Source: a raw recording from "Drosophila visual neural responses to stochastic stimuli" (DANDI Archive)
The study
The authors image neurons of the motion-detection circuit in the optic lobe of living Drosophila viewing visual stimuli. They alter ion channel expression in single cell types to ask how the timing of excitatory and inhibitory inputs relates to the speed tuning of motion detection.

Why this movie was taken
It is one of many recordings and was not chosen for what it shows, so it may be uneventful. This is a control female with no manipulation listed; other flies carry NaChBac or extra slowpoke in Mi1. Axons of Mi1 neurons, excitatory inputs to T4 cells, express GCaMP6f (brighter when calcium rises). One two-photon panel (930 nm excitation), fluorescence in grey. The clip is a late excerpt (raw frames 9613-10392 of 11369), with 4 raw frames averaged per frame: 195 frames, about 0.31 s apart, 0 to 59.69 s, assuming 13 Hz (the series header says 3 Hz, taken as an error). Averaging hides faster changes. Light smoothing, fixed contrast, enlarged 2x; scale not recorded; orientation uncertain. Frames appear already motion-corrected, so jumps or black margins may occur; bleaching is uncorrected. Stimulus type and times in this clip are not stored; horizontal stripes or uniform flicker are probably stray stimulus light.

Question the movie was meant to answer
Does calcium in control Mi1 axons change during the session, and if so where, when and how fast?

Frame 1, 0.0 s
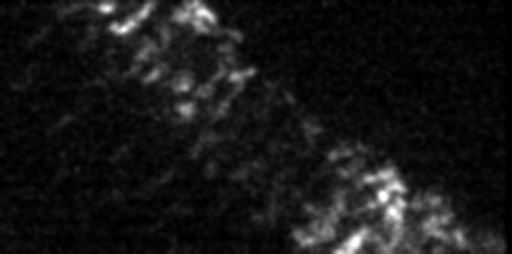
Mi1 neurons carry the ON signal, brightness increments, into the fly's motion circuit. From other work, each medulla column holds one Mi1; light reduces glutamate release from L1, which relieves inhibition of Mi1 and depolarizes it. Its voltage is largely graded, calcium enters through voltage-gated channels, and its axon terminal in the deep medulla releases acetylcholine onto T4 dendrites. T4 compares this excitation with differently timed inputs, including inhibition from Mi4 and CT1, so Mi1's kinetics can shape T4's speed tuning. The wider study shifts that timing with NaChBac or extra slowpoke, a calcium-activated potassium channel; this control fly supplies the normal reference.

Here GCaMP6f picks out Mi1 processes as beaded, branching arbors in two dense groups, joined by a sparse, dim stretch. The short swellings are probably presynaptic boutons, and the faint threads beside them thin neurites, though the layer cannot be assigned with certainty. Some swellings in the lower group, like segments of the upper one, are much brighter than their neighbours. That could mean higher calcium, more indicator, or simply more membrane in focus. One frame cannot separate these, so this is a starting level: only later changes at the same boutons can reveal activity.

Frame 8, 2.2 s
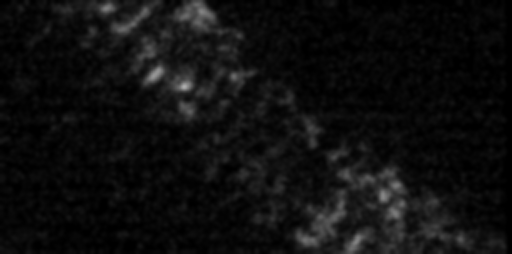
Calcium in the Mi1 axons probably rises briefly and then falls, though not in step across all boutons. The upper group brightens within about 0.3 s, its short swellings most clearly, and has faded by 1.2 s. Several of these swellings partly recover at 1.5 s, as does one side of the lower group, before most of the arbor dims to below its starting level at 2.2 s. Depolarization opening voltage-gated calcium channels, followed by pumping and buffering, would fit this speed, which is close to what GCaMP6f can follow.

The elongated swelling and its neighbour in the upper group end at or above their starting brightness, while the swelling just below them and the brightest lower-group segments lose signal. Since each Mi1 serves one column, these differences could reflect different local light histories. The swellings keep their positions, arguing against large sideways movement, but a slight focus shift could also dim some and spare others. Without stimulus times, this cannot be called an ON response.

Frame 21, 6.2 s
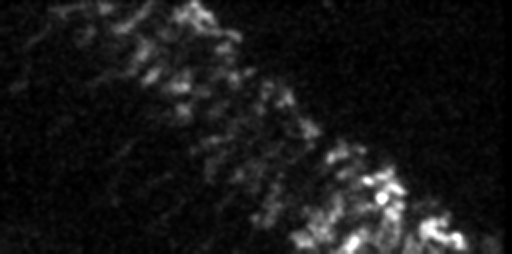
Calcium probably climbs across the middle stretch and the lower group of Mi1 axons over about 3 s, while the upper swellings return only to roughly their 2.2 s level. First, nearly the whole arbor dims to a low at 2.8–3.1 s. The middle stretch and the pair along the arbor's edge recover first, by 3.4–3.7 s. The outermost lower terminals are bright by 4.3 s, when the ring of boutons beside them is still weak; the ring intensifies mainly between 4.9 and 5.5 s, and the segment beneath it from 5.2 s. By 6.2 s the ring has risen about fourfold from its low and the outermost terminals about sixfold.

This staggered rise would fit neighbouring columns receiving light increments at different times. It outlasts GCaMP6f's own rise time, suggesting sustained or repeated depolarization keeps calcium entry ahead of extrusion. Acetylcholine release onto T4 would probably rise too, though it is not measured here.

The boutons keep their arrangement as they brighten, favouring calcium over sideways movement. A focus shift may still contribute, and could equally explain the shared dip near 2.8 s.

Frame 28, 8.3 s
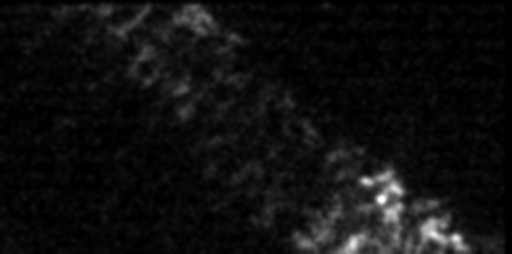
The lower Mi1 terminals probably keep their raised calcium for about 2 s, so the earlier climb looks like a plateau. After an arbor-wide peak at 6.5 s, their ring of boutons dims modestly, is strong again at 8.0 s, then loses about a third of its signal by 8.3 s yet stays well above its neighbours. Continued depolarization could keep calcium entry close to extrusion here, although more indicator in these terminals may also set them apart.

At 8.0 s the middle stretch loses about 40% of its signal within 0.3 s, along with the upper swellings nearest it, just as the lower group rebrightens and a faint strip between the ring and the outermost terminals nearly triples. The far upper processes hardly change. Columns seeing different light would fit. A simple tilt of the tissue should push the two ends of the arbor in opposite directions, so it explains this centre-out pattern poorly. Background striping, probably stray stimulus light, strengthens at the same moment, hinting that a change of stimulus caused the switch.

At 8.3 s almost the whole arbor dims, and an elongated upper swelling gives way to a ring-like outline; that change of shape suggests a focus shift as well.

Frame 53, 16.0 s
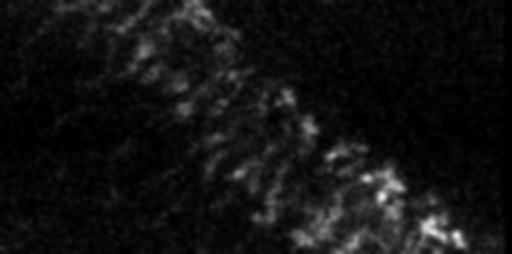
Mi1 calcium probably stays high in the lower ring, builds in the upper group, then falls almost everywhere before recovering in a different pattern. The ring is brightest at 8.6 s and still strong at 10.8 s. The elongated upper processes climb about fourfold over the same time, and the upper swellings flare with them at 11.1 s, when the ring is already easing. The middle stretch stays dim throughout. At 11.4 s the upper group loses about half its signal, and at 13.5 s the ring barely exceeds its neighbours. That weakens extra indicator as the sole reason it stood out. A shared light decrement could produce this fall: more glutamate from L1 would hyperpolarize Mi1, close calcium channels and let extrusion win, probably reducing drive to T4.

At 14.8 s the whole arbor rebounds within about 0.3 s, the middle stretch nearly doubling along with the ring. After a brief shared dip at 15.4 s, the middle boutons, edge pair and outermost lower terminals are again strong at 16.0 s, while the upper processes stay far below their 11.1 s peak. The balance has therefore shifted from the upper group to the middle columns, which would fit a change in where light reaches. The terminals keep their arrangement, but movement in depth could add to the shared dips.

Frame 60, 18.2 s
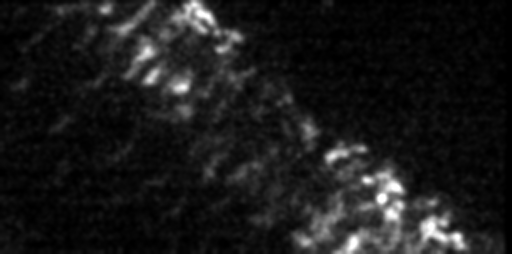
Mi1 calcium probably peaks across the middle stretch and lower group at 16.6 s, dips across the arbor, then rebounds first in the lower terminals and about 0.3 s later in the upper ones. Nearly all boutons have dimmed by 17.2 s and remain low at 17.5 s, yet keep their arrangement. By 17.8 s the lower ring has doubled and the outermost terminals and edge pair are back near their 16.6 s brightness; at 18.2 s the elongated upper processes and several short swellings about double while the ring stays strong. A shared light decrement, then increments reaching different columns in turn, would fit: Mi1 depolarizes, calcium channels reopen, and acetylcholine release onto T4 probably rises.

The middle stretch departs from this. Its boutons recover most of their 16.6 s level at 17.8 s, then slip as the upper group flares. This is the same change of balance as at 8.0 s, about 10 s earlier, and faint background striping, probably stray stimulus light, is again strong. A repeating stimulus could therefore be moving light away from the middle columns. The preserved layout makes gross sideways movement unlikely, without excluding a focus shift.

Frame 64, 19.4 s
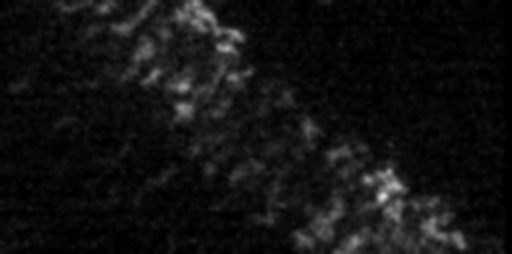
Mi1 calcium probably declines over about 1.2 s in the lower group, while the upper group holds until 18.8 s and then falls quickly. The outermost lower terminals and the curved process beside the ring lose about 40% of their signal by 18.5 s. The ring fades more gradually, and its round bouton stays bright through 19.1 s before dropping at 19.4 s. In the upper group, the elongated processes and most short swellings are as bright at 18.8 s as at 18.2 s, then lose about half their signal by 19.4 s. If this is calcium, extrusion and buffering overtake entry earlier in the lower columns than in the upper ones as Mi1 repolarizes. Drive to T4 would probably weaken, but unevenly.

Two upper swellings nearest the middle stretch go the other way at first, rising by about half at 18.8 s and staying raised at 19.1 s, so a uniform fall does not explain everything. Their columns may see different light. However, a thin process beside the lower group also emerges by 18.8 s and fades by 19.4 s, so a small focus shift may contribute.

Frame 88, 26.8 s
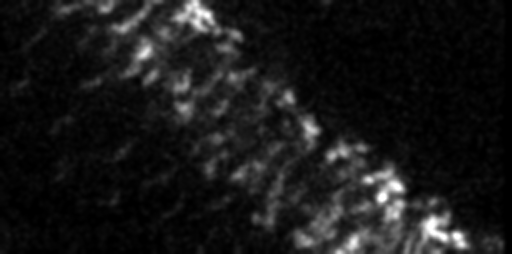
Mi1 calcium probably falls deeply in the upper group, and after a shared low near 24.0 s it rises across most of the arbor with the outermost lower terminals slightly ahead. The upper short swellings flare at 20.6 s while the middle stretch stays dim, then fade with small rebounds until they nearly vanish at 24.0–24.3 s. The middle stretch has already brightened at 23.1–23.7 s, about 10 s after it regained ground near 13–14 s. At 24.3 s the ring is weak but the outermost terminals have brightened; at 24.6 s the ring, middle and upper boutons all follow, peaking at 25.2 s. The arbor then dims by about half at 25.8 s and is strong everywhere by 26.8 s. Shared light changes on top of local ones would fit, depolarizing Mi1, reopening calcium channels and probably increasing acetylcholine release onto T4.

The two upper flares also favour different boutons: the lower short swellings at 20.6 s, the swelling above them at 26.8 s. A uniform gain change would not produce that. The middle stretch now brightens with the upper group, so their earlier opposition is not fixed. A slight sideways shift at 20.6 s and sharper neurites at 26.8 s show that movement adds to the signal.

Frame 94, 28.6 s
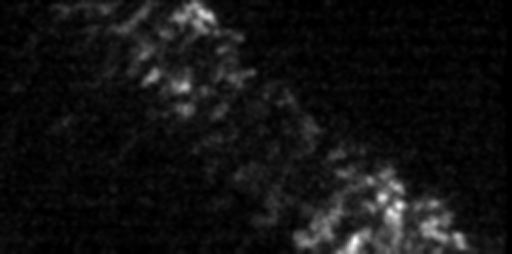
Mi1 calcium probably drops briefly across the arbor, recovers first in the middle stretch, then shifts away from it to the dense groups. Most boutons dim together at 27.1 s. The middle boutons and edge pair are bright again at 27.4–27.7 s, the outermost lower terminals by 27.7 s and the upper swellings by 28.0 s. The middle boutons, including the edge pair, then fade from 28.0 s and lose more than half their signal by 28.6 s, while the segment beneath the ring and the faint strip between ring and outermost terminals brighten.

This loss over about 0.6 s suits calcium extrusion after channels close, with GCaMP6f decay adding lag. Middle columns could be seeing darkening, or be suppressed by light around them; other work describes antagonistic surrounds in several lamina and medulla neurons [PMC13211874]. The same switch occurred at 8.0 and 18.2 s, so it recurs about every 10 s, each time with background striping that is probably stray stimulus light. That regular timing favours a visual cause over spontaneous movement, although stimulus-driven movement remains possible.

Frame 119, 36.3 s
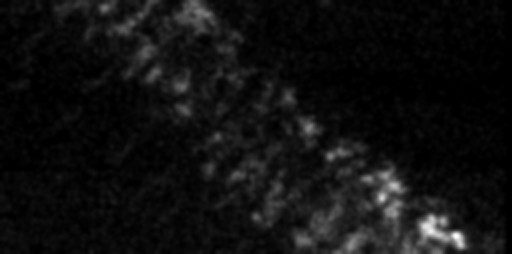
Mi1 calcium probably stays high in the two dense groups until about 32 s, falls across the arbor, then returns first in the middle stretch. At 29.8 s the ring and inner lower boutons are at their strongest. The elongated upper processes flare at 30.2 and again at 31.7 s, the second time with most short swellings, while the middle stretch stays comparatively dim. By 32.6–32.9 s nearly every bouton has faded, as if shared darkening had closed calcium channels and let extrusion win.

At 33.2 s the middle boutons and edge pair are already bright while the ring and outermost terminals remain low; the lower terminals follow by 33.8 s. The outermost ones reach a high level by 35.1 s and hold it to 36.3 s, as the ring only keeps its level and the upper group never regains its earlier flares. Middle columns also regained ground near 13–14 and 23 s, so excitation of T4 probably passes from the dense groups to the middle columns about every 10 s. Bleaching cannot explain this rebound, and a tilt through focus poorly explains a gain in the middle of the arbor.

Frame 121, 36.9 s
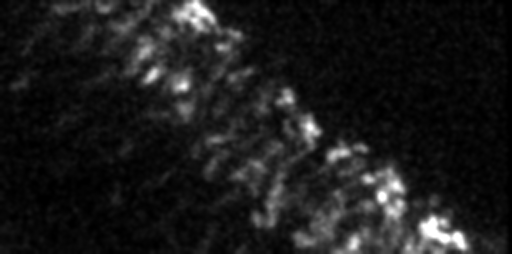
Calcium probably jumps in Mi1 axons across most of the arbor within about 0.3 s, after a slight dip at 36.6 s in the upper group and middle stretch. By 36.9 s the elongated upper processes, the short swellings, the pair along the arbor's edge and the ring's boutons brighten together, without the lower-then-upper order seen at 17.8–18.2 s. A light increment reaching many columns at once would fit: less glutamate from L1, Mi1 depolarization, and calcium entry fast enough for GCaMP6f to report. T4 would then probably receive broader excitation.

The upper group and edge pair gain most, two- to threefold, and the ring about half again. The outermost lower terminals, already bright, gain least; parts of them reach the top of the display range, hiding some of the rise. The lowest upper swelling also doubles but stays dimmer than its neighbours. A thin neurite running from an edge bouton toward the lower group becomes distinct and other outlines sharpen, so better focus may contribute to the rise.

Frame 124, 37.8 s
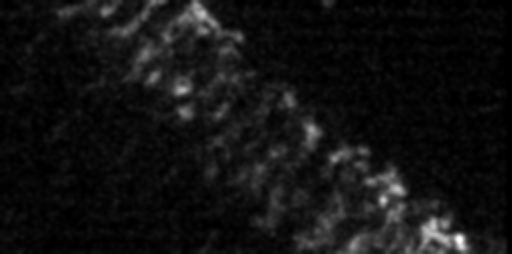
Mi1 calcium probably drops, rebounds and drops again through most of the arbor within 0.9 s of its jump. Most boutons dim at 37.2 s; at 37.5 s the ring, curved process, edge pair, middle stretch and upper swellings all recover much of their 36.9 s brightness, and by 37.8 s they have fallen by about 40% again. The outermost terminals stay bright until 37.5 s and then weaken, so they lose signal last. Two light increments in quick succession, each followed by repolarization that closes calcium channels and lets extrusion win, would fit; terminals that hold on may have kept some entry going, though display saturation could hide an earlier decline.

The second rise shows that the 36.9 s jump was not a single-frame accident, and the terminals keep their layout in both. The final drop may not be purely calcium. At 37.8 s the elongated upper processes thin to a forked outline, a neurite beside them sharpens, and the lowest upper swelling stays distinct while its neighbours fade, so a focus shift probably contributes.

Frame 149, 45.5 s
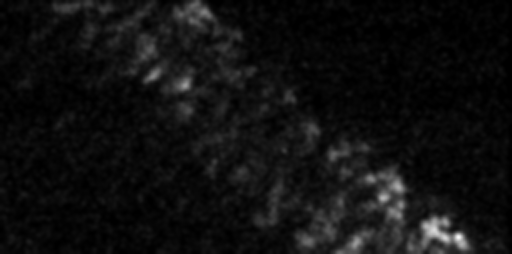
Mi1 calcium probably falls to about half across the arbor by 38.5 s, returns first in the lower and then the upper group, and later shifts back to the middle and outermost columns. The ring, the segment beneath it and the outermost terminals brighten at 39.1–39.7 s, and the upper group flares at 40.0 s. A smaller rise at 41.5 s favours the inner lower boutons and upper processes. The middle stretch stays comparatively weak through these rises. The outermost terminals fall from 40.0 s and reach their lowest level near 42.5 s, when the ring is low too.

From 43.4 s the middle boutons recover, and at 44.9–45.2 s most of the arbor brightens together, the outermost terminals most strongly; at 45.5 s they keep more signal than the ring. Darkening followed by brightening would fit: Mi1 repolarizes, extrusion clears calcium, then entry resumes, shifting excitation among T4 cells. The weak middle near 39–42 s and its return near 43 s come about 10 s after the same changes near 28 and 33 s, which supports a repeating stimulus. The forked upper outline is lost at 39.1 and 45.5 s, so focus changes may still contribute.

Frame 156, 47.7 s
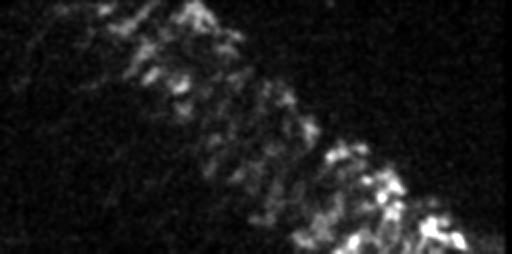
Mi1 calcium probably falls across the arbor for about 0.6 s, then rebounds in two steps that the lower group holds better than the rest. Nearly all boutons, including the outermost lower terminals, fade together by 46.2 s, as if shared darkening had let extrusion outpace entry. By 46.8 s the ring, outermost terminals, upper swellings and edge boutons have brightened.

The ring's round bouton and the outermost terminals then stay bright through 47.4 s, while the upper and middle boutons slip back. Continued depolarization in the lower columns would fit, keeping T4 excitation higher there. At 47.7 s the curved process, edge pair and upper processes jump within about 0.3 s, a broad rise that now includes the middle stretch, weak at 45.5 s.

The ring's layout is preserved throughout, but thin neurites beside the upper group also sharpen at 47.7 s, so better focus probably adds to this last jump, and a focus shift could also explain the shared dip.

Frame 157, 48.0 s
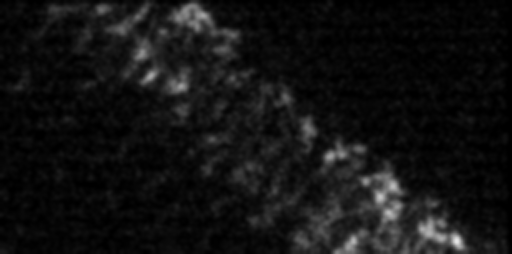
Calcium probably falls throughout the Mi1 arbor within about 0.3 s, so the broad jump at 47.7 s lasted only one frame. The ring's boutons lose about 40% of their signal together, as do the edge pair and the outermost lower terminals; the middle stretch loses about a third. Repolarization closing calcium channels, with extrusion clearing what had entered, could do this, but so deep a drop is near the limit of GCaMP6f's decay. Drive to T4 would then weaken across many columns at once.

Movement also contributes. The ring keeps its layout, but the whole arbor shifts slightly sideways in this frame, the upper group dims less than the lower one, and a thin process at its outer end becomes slightly clearer while threads below it fade. Faint background striping, absent at 47.7 s, returns with the drop. It did so near 8.0, 18.2 and 28.0 s too, and signal moved away from the middle stretch there and near 39 s, so this moment falls on the same cycle of about 10 s. That strengthens a visual link, without separating calcium from any movement the stimulus may provoke.

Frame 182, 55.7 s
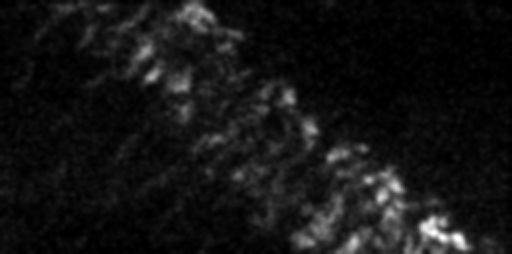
Mi1 calcium probably moves through several local peaks: lower terminals, then upper swellings, then the middle and outermost columns. At 48.6 s the ring and especially the segment beneath it flare while the upper and middle boutons fade, nearly vanishing by 49.2 s. The ring brightens again at 50.2 s, and the upper swellings peak with or just after it at 50.5 s. At 52.6 s two short upper swellings flare strongly, with a smaller rise in the inner lower boutons, while the middle stretch and outermost terminals stay low. Such a confined flare suits a light increment seen by a few columns.

By 53.2 s the ring and outermost terminals are low. The middle boutons and edge pair lead the recovery at 53.5–53.8 s. The ring and outermost terminals rise at 54.2 s, and most of the arbor brightens together at 55.1–55.4 s, the edge pair more than threefold above its typical level. By 55.7 s all have eased, the outermost terminals least. T4 excitation has probably moved back to the middle and outermost columns, about 10 s after the similar recovery near 43–45 s. A thin process joining the ring to inner boutons emerges at 53.2 s and fades by 55.7 s, so focus changes may contribute.

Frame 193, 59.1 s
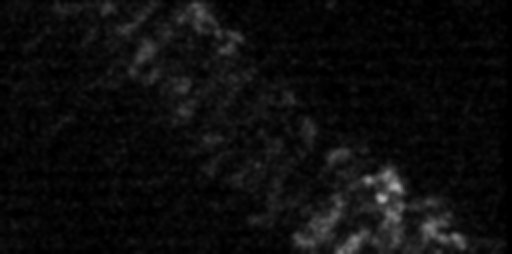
Mi1 calcium probably surges across nearly the whole arbor twice, at 56.6 and 57.8 s, and after the second surge about halves within 0.3 s. After a brief low at 56.0 s, the ring, middle boutons, edge pair, upper swellings and outermost terminals all brighten by 56.6 s. They slip back by 57.2 s, then flare again, the outermost terminals peaking at 57.5 s and the curved process, edge pair and upper group at 57.8 s. Shared light increments would fit, with the outermost columns slightly ahead on the second one.

At 58.2 s almost every region has lost about half its signal. The ring and the segment beneath it then recover to about two thirds of their peak at 58.5–58.8 s while the upper and middle boutons keep falling; by 59.1 s the ring too has faded. Darkening that closes calcium channels, letting extrusion win, would fit, and T4 would probably lose excitation across many columns. This loss from the middle stretch, again with background striping, comes about 10 s after the drop at 48.0 s.

The ring's arrangement persists, but neurites sharpen at the flare and fade afterward, so a focus shift may contribute.

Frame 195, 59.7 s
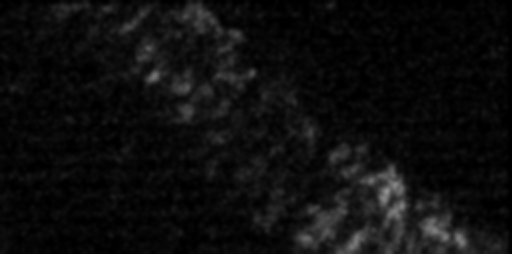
Mi1 calcium probably stays low overall after the earlier fall, with no arbor-wide rebound. The ring's round bouton holds its signal through 59.4 s, then dims and turns elongated by 59.7 s, while the segment beneath the ring ends unchanged and the outermost lower terminals gain modestly. Two upper swellings brighten in turn, one at 59.4 s and its neighbour at 59.7 s, when a short side process also appears. Small local calcium entries could do this, but calcium would not reshape a bouton, so a slight shift in plane probably contributes.

Over the whole clip, Mi1 signal rises and falls repeatedly within about 0.3 to 3 s. Beneath these changes the balance between terminals alternates about every 5 s: the middle stretch and outermost terminals gain, then lose, in a cycle of about 10 s that keeps step with background striping. Because both states show the same boutons in the same places, and the change is confined to patches of the arbor, columns receiving different light in two stimulus phases is the likelier main cause. Without stimulus times or a calcium-independent marker, stimulus-driven movement is not excluded and ON responses are unproven.

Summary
Mi1 neurons relay brightness increments to T4. Light lowers L1 glutamate release, Mi1 depolarizes, calcium enters its terminals, and acetylcholine excites T4 (all from other work). GCaMP6f signal here changed on two time scales. Fast rises and falls of about 0.3–3 s were largely shared: deep lows came near 2.8, 13.5, 24.0, 32.9, 38.5 and 46.2 s, and arbor-wide jumps at 36.9, 37.5, 47.7, 56.6 and 57.8 s. Beneath them, the balance between terminals alternated with a period of about 10 s. The middle stretch gained ground from about 3, 13, 23, 33, 43 and 53 s and lost it near 8, 18, 28, 38–39, 48 and 58 s. On average it was about 1.5 times brighter, and the edge pair 1.8 times, in the half-cycle that favoured them; the outermost terminals also gained, the ring did not change, and a faint strip beside the outermost terminals did the opposite.

The two states show the same boutons in almost the same positions, and the gain is confined to patches. This fits columns responding differently in two phases better than two focal planes. Small movements still occur, as at 20.6 and 48.0 s.

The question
Probably yes. Calcium in control Mi1 axons changes, on a slow cycle of about 10 s and in faster transients. Background striping, probably stray stimulus light, is stronger in the half-cycle when the middle is weak, so the slow cycle is probably timed by the stimulus. The fast transients are plausible as calcium: in another control fly of this dataset, Mi1 axons rose about fivefold within about 0.6 s, in step with background light every 4 s, fell to a plateau and returned to baseline. Other work reports the same shape for Mi1 terminals during flashes [PMC13211874]. One-frame jumps and drops remain partly ambiguous because outlines changed too. Without stimulus times, no change can be called an ON response, and frame averaging hides true kinetics. Bleaching did not dominate.

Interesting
1. Patches of Mi1 terminals alternate about every 5 s. A stimulus with two alternating phases may drive different columns in each. Fairly confident of the cycle, moderately of its cause. Align fluorescence to the stimulus log and map each terminal's receptive field with local flashes.

2. The ring and outermost terminals often rise together, yet their relative strength changes with the cycle; the outermost led at 4.3 and 24.3 s and lost most near 42.5 s. Separate columns with their own light histories could do this. Moderate confidence. Repeat with a calcium-independent fluorophore such as tdTomato.

3. Fast fluctuations are shared by most terminals. They could be full-field luminance changes seen by every column, or movement in depth. Low confidence. Record a photodiode trace, image fast volumes with a structural marker, and repeat in blind flies.

